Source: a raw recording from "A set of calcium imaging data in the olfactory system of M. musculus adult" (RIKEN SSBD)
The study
In vivo two-photon GCaMP imaging of sensory neuron cell bodies, their axon terminals in glomeruli, and mitral/tufted cells, comparing activity during nasal airflow (natural breathing, artificial sniffing or continuous flow) and during odors at several dilutions.

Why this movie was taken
It is one trial of a series with guaiacol or acetophenone under periodic or continuous airflow. Here the labels indicate acetophenone 1:100 with continuous nasal airflow replacing sniff pulses; the odor itself may be pulsed. The cells are mitral/tufted cells, inferred to be dendrites in glomeruli; the GCaMP variant is not recorded. Both panels show the same 509 x 24 µm strip (0.66 µm per pixel, enlarged 3x). Top, gray: fluorescence, fixed contrast, lightly smoothed. Bottom: dF/F against the mean of 47-52 s, 4 µm blur: black no change, red +30%, yellow +80%, white +150% or more, blue -25%, cyan -50%. Frames are 0.106 s apart, each the mean of 3 scans, covering 47.0-68.8 s of a 76 s recording. Stimulus times are not recorded; odor onset near 54 s is inferred from sampled trials of the series. There is no breathing trace and no motion or bleaching correction, and detector offset is not subtracted.

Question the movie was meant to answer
Does fluorescence along the strip change around the inferred odor time under continuous airflow, and if so where, when and in which direction?

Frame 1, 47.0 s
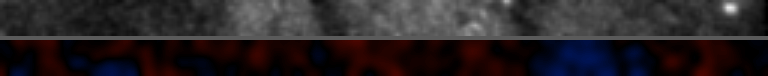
The strip probably crosses several glomeruli of the olfactory bulb, where mitral and tufted cells spread their apical dendritic tufts. In each glomerulus, sensory axons expressing one receptor type release glutamate onto these tufts, and calcium entering during depolarization brightens GCaMP, while periglomerular and short-axon cells restrain the response. Three brighter neuropil domains, roughly 60-120 µm wide and separated by darker gaps, fit neighbouring tufts with little-labelled tissue between them, though one plane cannot prove those borders. The compact bright spot near one end, about 12 µm across, could be a small soma or a dendrite cut in cross-section.

In other work, sensory neurons respond to airflow pressure as well as odor, so sniffing itself paces the bulb (PMC7378796). Here continuous airflow replaces the pulses, so the trial asks what acetophenone does without that rhythm, and whether each glomerulus is excited or suppressed.

For now the tufts are in their pre-odor state, about 7 s before the inferred onset. Most of the strip stays within a few percent of baseline, much of it probably noise. The broadest departure is a dip of about 5-10% in the domain nearest the bright spot, which may be lower ongoing calcium in that tuft or slight tissue movement; one frame cannot separate these.

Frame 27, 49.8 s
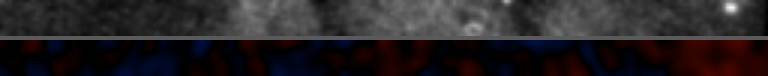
The tufts stay in their pre-odor state: over these 2.8 s no glomerular domain moves to a new calcium level. Each domain's average stays within about 5% of baseline, and only small patches come and go with departures up to about 10%. The domain that was low at 47.0 s is back at baseline within about 0.4 s and slightly above it by 48.8 s, so the earlier dip was a passing fluctuation, not a sustained lower calcium level.

The dim neuropil around the bright spot fluctuates most, from about 10% above baseline at 47.6 s to about 5% below near 48.1-48.8 s and slightly high again at 49.8 s. Since its patches span tens of micrometres, spontaneous activity shared among a glomerulus's mitral and tufted dendrites could contribute. Small tissue shifts and photon noise in dim tissue explain these patches equally well.

Airflow-driven activity that is steady could still be present, because this interval helps define the baseline and constant calcium would read as no change.

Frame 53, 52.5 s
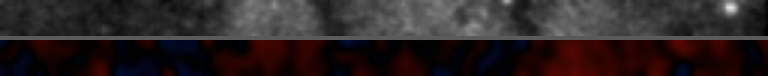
The dendrites near the bright spot seem to be going through brief, shared fluctuations, still ahead of the inferred odor onset. The dim neuropil there rises roughly 15% at 50.1-50.2 s, falls to about 10% below baseline at 50.7-50.8 s, returns to baseline by 51.2 s, dips again to about 13% below at 51.9 s and is about 10% up at 52.1 s. By 52.5 s that rise has faded and the neighbouring bright domain is raised by about 7%. One such frame does not establish a response.

These swings span tens of micrometres and the neuropil on both sides of the spot moves together, which makes photon noise alone a weak explanation. Shared spontaneous bursts or irregular airflow drive in the mitral and tufted dendrites could cause them. The compact spot follows the same swings while holding its position, so slight focus movement is just as possible, and in dim tissue small absolute changes give large percentages. The middle domain shows only weak, mixed patches, so the strip is not rising as a whole.

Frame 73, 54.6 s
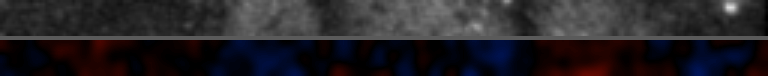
No excitation has reached any glomerular tuft by 54.6 s, about 0.6 s after the inferred onset, so the mitral and tufted cells remain in their pre-odor state. The middle domain stays within about 5% of baseline throughout. The domain nearest the bright spot wavers more: it is raised by about 4-9% until 53.5 s, returns to baseline at 54.0 s, rises about 12% at 54.2 s, then falls about 8% below baseline at 54.5 s before returning. These swings are little larger than those seen earlier, so they fit ongoing activity or slow baseline drift and do not show inhibition between neighbours. Acetophenone may still be travelling to the receptors.

The dim neuropil around the bright spot also rises and falls by about 5-7%, as before. Small focus shifts could produce such brief reversals there as easily as shared bursts. No tuft carries a clear shared rhythm yet, so steady airflow alone is not pacing them visibly.

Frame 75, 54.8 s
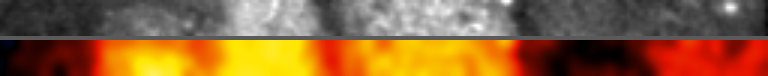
Acetophenone has probably reached the receptors, because mitral and tufted tufts in separate glomeruli now fill with calcium within about 0.2 s. The bright domain farthest from the bright spot leads, reaching roughly 35-40% above baseline at 54.7 s while the middle domain has barely begun to rise. By 54.8 s the two are up about 80% and 65%, and a patch of dim neuropil beyond the leading domain has jumped about 70-80%. That patch is probably a fourth glomerulus, dim at rest, so my earlier count of three domains was too low.

The stagger of about one frame could reflect sensory inputs with different latencies, or different local inhibition; in other work, inhalation-linked glutamate input to these dendrites already varies in onset and duration (PMC8059884). The domain nearest the bright spot has not yet joined and sits near baseline. The neuropil around the bright spot has risen about 30%, roughly twice its largest earlier swing, so it is probably starting to respond ahead of that domain. Such sharply bordered differences fit odor-driven glutamate release far better than tissue movement.

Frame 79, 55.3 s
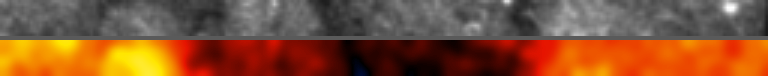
Acetophenone now appears to excite every sampled tuft, but in sequence and briefly. The domain nearest the bright spot is late: it rises from near baseline at 54.8 s to roughly double by 55.0 s. The neuropil around the bright spot climbs to about 80%, about five times its largest earlier swing, so it responds too. The outermost dim neuropil beyond the fourth glomerulus rises last, reaching about 70% at 55.1 s.

The early tufts are already losing calcium. The leading domain falls steadily from 54.8 s, while the middle domain drops from about 85% at 54.9 s to near baseline by 55.3 s. The fourth glomerulus reaches about 140%, then declines to roughly 70%.

Sensory input latency and inhibition probably set these delays. Rapid loss of excitation, helped by periglomerular or granule-cell inhibition, could end the middle tuft's burst. A fall within about 0.3 s is possible for a fast GCaMP, since GCaMP6f decays in roughly 150 ms in cortical neurons (PMC7378796), and preserved texture with opposing time courses argues against a shift of the tissue.

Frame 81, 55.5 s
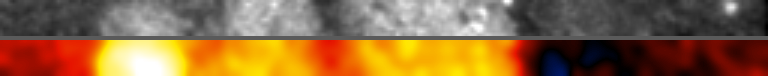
Acetophenone excitation is coming in repeated bursts: the leading and middle glomerular tufts refill with calcium together, about 0.6-0.7 s after their first rise. At 55.4 s both were still within about 15% of baseline; one frame later each is up nearly 70%. The fourth glomerulus, which never emptied, climbs from about 80% to nearly 130%.

The domain nearest the bright spot falls instead, from about 45% to baseline within 0.2 s, and the outermost neuropil also declines. Both peaked late in the first burst, so they may simply be lagging again, though lateral inhibition from the reactivated middle glomerulus could deepen the fall.

Pulsed odor delivery or residual breathing-linked drive could pace this; two bursts do not establish a rhythm. The tufts' texture stays in place and neighbouring domains move in opposite directions, favouring neural activity over tissue movement.

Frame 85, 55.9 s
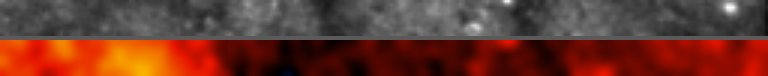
The glomeruli complete a second burst in much the same order as the first, so their timing differences look like a property of each glomerulus. The leading tuft peaks near 80% at 55.6 s and falls first; the middle tuft peaks near 95% at 55.6 s, still holds about 80% at 55.7 s, then drops to about 10% by 55.9 s.

The domain nearest the bright spot again lags, rising to only about 40% at 55.7 s against roughly double before. It rises while the middle tuft is still near its peak, so lateral inhibition seems a less likely cause of its earlier fall than delayed drive. Its smaller peak could reflect receptor adaptation or presynaptic inhibition. The fourth glomerulus declines from about 145% to about 55%, and the outermost neuropil rises late, to about 45%.

Small round profiles in the gap between the fourth glomerulus and the leading tuft, about 7-8 µm across, brighten to roughly double at 55.6 s and fade with the burst. They brightened less in the first burst, so these are probably small juxtaglomerular cells or thick dendrites being recruited progressively, rather than structures moving into focus. Shared bursts about 0.6-0.7 s apart suggest a common pacemaker, probably pulsed odor or residual breathing.

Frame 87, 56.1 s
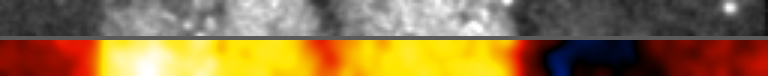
Acetophenone drives a third burst, and the glomeruli again join in a set order, strengthening the idea that each has its own response timing. By 56.0 s the leading tuft is up about 40% and the fourth glomerulus about 80%, while the middle tuft has reached only about 30%; one frame later the leading and middle tufts are both near 80% and the fourth exceeds 120%. The peaks are not shrinking in the leading and middle tufts, so they show little adaptation so far.

The domain nearest the bright spot moves the other way, returning to baseline with only a patch about 10% below it, while the outermost neuropil falls from about 40% to 20-25%. Delayed drive explains their being out of phase; weak inhibition within part of the late domain could add the small patchy dip.

The middle tuft's second and third rises begin about 0.6 s apart. Probably pulsed odor or breathing still paces it.

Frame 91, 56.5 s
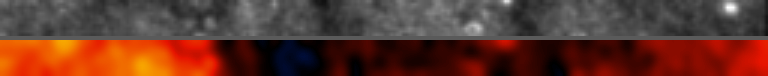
The glomeruli complete a third burst in nearly the same order, so each seems to keep its own phase within a shared cycle. The leading tuft falls first, from about 80% at 56.1 s to baseline by 56.5 s. The middle tuft peaks one frame later, near 95%, then drops to about 5-10%. The domain nearest the bright spot swings from baseline to about 50% at 56.3 s and back, while the outermost neuropil peaks last, near 55% at 56.4 s. The fourth glomerulus again keeps about 50%.

The late domain climbs while the middle tuft is near its peak, so its low phase looks more like its own trough than inhibition from that neighbour. In other work, mitral and tufted cells prefer different breathing phases; sensory input latency and local inhibition could set the lags here.

The middle tuft has emptied near 55.3, 55.9 and 56.5 s, so the pacemaker runs at roughly 0.6 s, probably pulsed odor or breathing.

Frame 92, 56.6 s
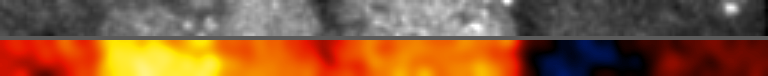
Acetophenone starts a fourth burst: the leading and middle glomerular tufts go from baseline and about 7% above it, respectively, to roughly 50% each within one frame, while the fourth glomerulus climbs from about 50% to 90%. The two tufts rise too closely together in this frame to tell which leads. The rise comes about 0.6 s after the last, supporting a steady shared drive.

The domain nearest the bright spot is again in its trough, at about baseline with a patch 10% below, and the outermost neuropil drops from about 45% to 30%. Opposite changes across the sharp border beside the middle tuft are hard to explain by one focus shift.

The bright tufts showed no comparable rhythm before odor, so steady airflow alone does not drive these bursts. The 0.6 s cycle equals the artificial sniff cycle used elsewhere in this series, and a repeat trial bursts at the same times within about 0.1 s. Free breathing would not be expected to line up so closely, so the stimulus itself is probably pulsed, as odor or as the flow carrying it.

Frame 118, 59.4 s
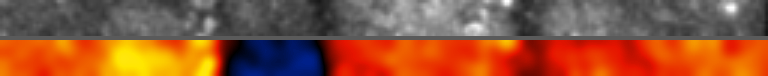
The leading glomerular tuft keeps bursting with its neighbours but weakens steadily, while the middle tuft does not. Its peaks fall from about 65% at 56.7 s to 50%, 45%, 40% and just under 30% by 59.2 s, and its troughs sink from baseline at 57.1 s to about 15% below from 58.3 s. Over the same five bursts the middle tuft still peaks near 85-95% and empties only to about 10-15%. The sharp border between them makes focus shift or bleaching an unlikely sole cause.

Periglomerular or short-axon inhibition, perhaps with receptor adaptation, could be cutting the leading tuft's calcium at every phase of the cycle. Selective adaptation of its sensory input is possible, because the loss is confined to this glomerulus. The fourth glomerulus weakens only mildly, from about 130% to 110% at its peaks, and never empties, staying above 40%. The small round profiles beside it hold their peaks at about 115-120%.

The domain nearest the bright spot keeps alternating, from about 5% below baseline to 35-50% above, about 0.15 s behind the leading tuft. The drive therefore keeps its rhythm while one glomerulus loses its share of the response.

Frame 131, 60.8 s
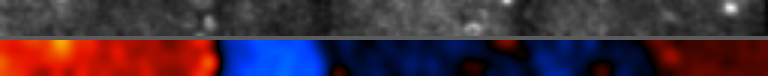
The leading glomerular tuft is still bursting, but around a level that has sunk to its pre-odor baseline. It swings from about 20% below baseline at 59.5 s to 25% above at 59.8 s, down about 20% at 60.1 s, up nearly 30% at 60.3 s, then about 27% below at 60.8 s. The middle tuft and fourth glomerulus peak with it, near 85-90% and 100-110%, supporting the same shared drive about every 0.6 s. The domain nearest the bright spot still lags, peaking near 45% at 59.9 s and 40% at 60.5 s.

The leading tuft's peaks are much smaller than in the first bursts and its troughs deeper, although the last peaks no longer shrink. Periglomerular or short-axon inhibition probably cuts its resting calcium between bursts, though adapted sensory input could lower it too; bleaching or slow focus drift would have to spare the tuft beside it. At 60.8 s the middle tuft also slips about 5% below baseline and the fourth glomerulus falls to roughly 20%. That may be a deeper trough or fading odor drive; one trough cannot tell.

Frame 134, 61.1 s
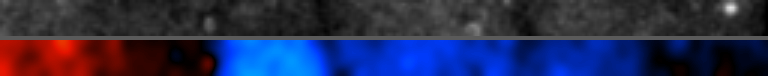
The acetophenone drive has probably stopped: the burst due near 60.9 s never comes after ten regular ones, and all the glomerular tufts lose calcium together. The middle tuft falls from about 5% to 17% below baseline within one frame and stays near 20% below, while the leading tuft settles near 35% below. The domain nearest the bright spot no longer alternates with them but sits about 15% below. The fourth glomerulus, which had never emptied, nears baseline at about 7%, while the outermost neuropil still holds about 20%. The deep trough at 60.8 s therefore looks like the start of the off-response.

Several tufts now sit below their pre-odor level, so something probably suppresses their ongoing activity. Periglomerular or granule-cell inhibition outlasting the last pulse, or adapted sensory neurons releasing less glutamate, could do this. Bleaching or focus drift is not a sufficient explanation, because the bright spot stays bright, losses differ sharply between neighbours, and a repeat trial shows the same dip. Only 0.3 s has passed, so a delayed burst remains possible.

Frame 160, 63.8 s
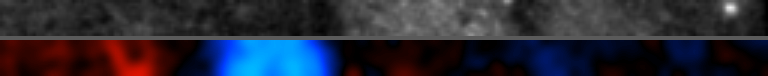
The glomeruli settle into separate after-odor states. The leading tuft stays suppressed, about 35-40% below its pre-odor level throughout, while the middle tuft returns to baseline by 61.5 s and remains there. Most of the shared dip was therefore a brief off-response of about half a second, not lasting inhibition. The domain nearest the bright spot recovers more unevenly, to within about 5% of baseline. No burst returns over 2.7 s, supporting the end of odor drive.

The leading tuft probably had high ongoing activity, perhaps airflow-driven, that is now lost through adapted sensory input or prolonged periglomerular inhibition. Its sharp border beside the recovered middle tuft argues against general bleaching, and the loss recurs at the same size in a repeat trial. Its suppression does not simply follow burst size, because the fourth glomerulus, the most excited, rebounds from about 7% to 20% at 61.5 s and stays raised by 10-20%, strongest, about 25%, along an oblique, dendrite-like process. Lingering drive or slow calcium clearance could sustain that, while the outermost neuropil fades from 20% toward 7%.

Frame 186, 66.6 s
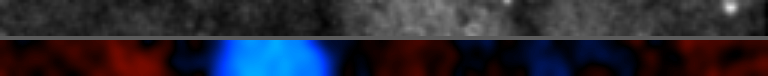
The glomeruli hold their after-odor states, with the leading tuft still about 40% below its pre-odor level more than 5 s after the drive ended. It is now about as dim as the surrounding neuropil, so much of its earlier brightness probably came from high ongoing calcium; with detector offset unsubtracted, the true loss may be larger. Fast GABA-A inhibition would need continued interneuron firing to last this long. Adapted sensory input is plausible: in other work, glomerular habituation after prolonged odor reflected reduced peripheral input (PMC4585128). It need not be the whole cause, since blocking the rat olfactory nerve left the bulb's spontaneous firing unchanged (PMC3166066). A steady middle tuft beside it still argues against general bleaching.

The fourth glomerulus fades only slightly, to about 10%, along with its oblique process at about 20%. It lost calcium within a few tenths of a second between bursts, so the slow clearance I suggested seems less likely than continuing weak activity or a small focus change. Around the bright spot, neuropil keeps wavering by 5-12% as before odor, so its final rise is not a response.

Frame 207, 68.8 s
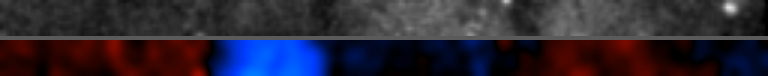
The leading glomerular tuft is starting to regain its ongoing calcium: its deficit, flat until 66.9 s, eases from about 40% to just under 30% below the pre-odor level by 68.8 s. The neighbouring middle tuft stays at baseline, so a strip-wide brightness drift is unlikely, and a repeat trial shows a similar delayed recovery, which makes local focus drift a poor explanation.

Recovery over many seconds fits sensory neurons regaining their ongoing drive after adaptation, or slow release from inhibition; the movie cannot separate them. GABA-B restraint of the axon terminals remains possible, because in other work it acts both tonically and after sensory input and sets the strength of glutamate release (PMC8578712).

The fourth glomerulus holds near 5-15%. The domain nearest the bright spot varies between about 7% below and 10% above baseline without the earlier shared bursts. Under nominally continuous airflow, then, all the tufts were excited in ten staggered bursts from about 54.7 to 60.6 s, and afterward one lost ongoing activity for at least 8 s.

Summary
Mitral and tufted dendrites gather in glomeruli, where sensory axons excite them and local interneurons shape the response; GCaMP reports the resulting calcium. This strip probably crosses at least four glomeruli plus dimmer neuropil. From 47.0 to about 54.6 s, under continuous airflow, the tufts showed only weak, local fluctuations and no rhythm. At 54.7-54.8 s the leading, middle and fourth glomeruli filled with calcium; the domain nearest the bright spot followed by 55.0 s. Ten bursts then came every 0.6 s until about 60.6 s. The leading and middle tufts rose almost together, the domain nearest the bright spot and its surrounding neuropil followed about 0.15 s later, and the fourth glomerulus stayed raised between bursts. The leading tuft's peaks shrank from about 80% to under 30% while the middle tuft's stayed near 85-95%. Pulsed stimulus delivery probably paced the bursts, with sensory input latency and inhibition setting the lags. From 60.8 s the bursts stopped. The middle tuft recovered by 61.5 s, the fourth stayed 10-20% raised and faded, and the leading tuft sat about 40% below its pre-odor level until 66.9 s, easing to just under 30% below by 68.8 s.

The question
Yes, fluorescence changes, and the movie answers where, when and in which direction clearly, but the cause only partly. Excitation begins at 54.7-54.8 s, about 0.7 s after the inferred onset, in three glomeruli (54.8 s). The fourth bright-spot-side domain joins by 55.0 s, and at 56.1 s it is back at baseline while the others peak. The neuropil around the bright spot also responds: it reaches about 80% and repeats in all ten bursts, against earlier swings of at most about 16%. Shared loss begins at 60.8 s, and the leading tuft's lasting decrease shows at 63.8-68.8 s. A repeat acetophenone trial shows the same bursts within about 0.1 s and the same leading-tuft loss, so chance activity, drift and bleaching are poor explanations. Without stimulus times or a blank trial, the movie cannot fully separate odor from a pressure change delivered with it.

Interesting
1. The leading tuft was strongly excited, weakened burst by burst, then lost ongoing calcium for at least 8 s. In a guaiacol trial the same tuft dipped with each pulse while its neighbours were excited, yet showed no lasting loss, so strong activity next door is not enough to silence it. Adapted sensory neurons or sustained inhibition could do so. I am confident of the decrease, not of its cause. Image axon terminals and tufts together, block GABA receptors locally, and stop the airflow to measure resting drive.

2. Bursts persisted under nominally continuous airflow at 0.6 s, the artificial sniff cycle of the periodic trials. They kept their timing across two trials, which fits a pulsed stimulus better than free breathing, and each glomerulus kept its own lag. Record odor concentration, nasal pressure and breathing, and compare steady with pulsed odor.

3. The fourth glomerulus was dim at rest yet gave the largest relative response, and afterward stayed slightly raised along an oblique process. Small round profiles beside it grew from about 65% in the first burst to about 115-120%, possibly juxtaglomerular cells recruited progressively. A dim baseline inflates percentages, so I am moderately sure of the ranking. Test dilutions with offset-corrected signals, and trace the process and profiles in a volume.

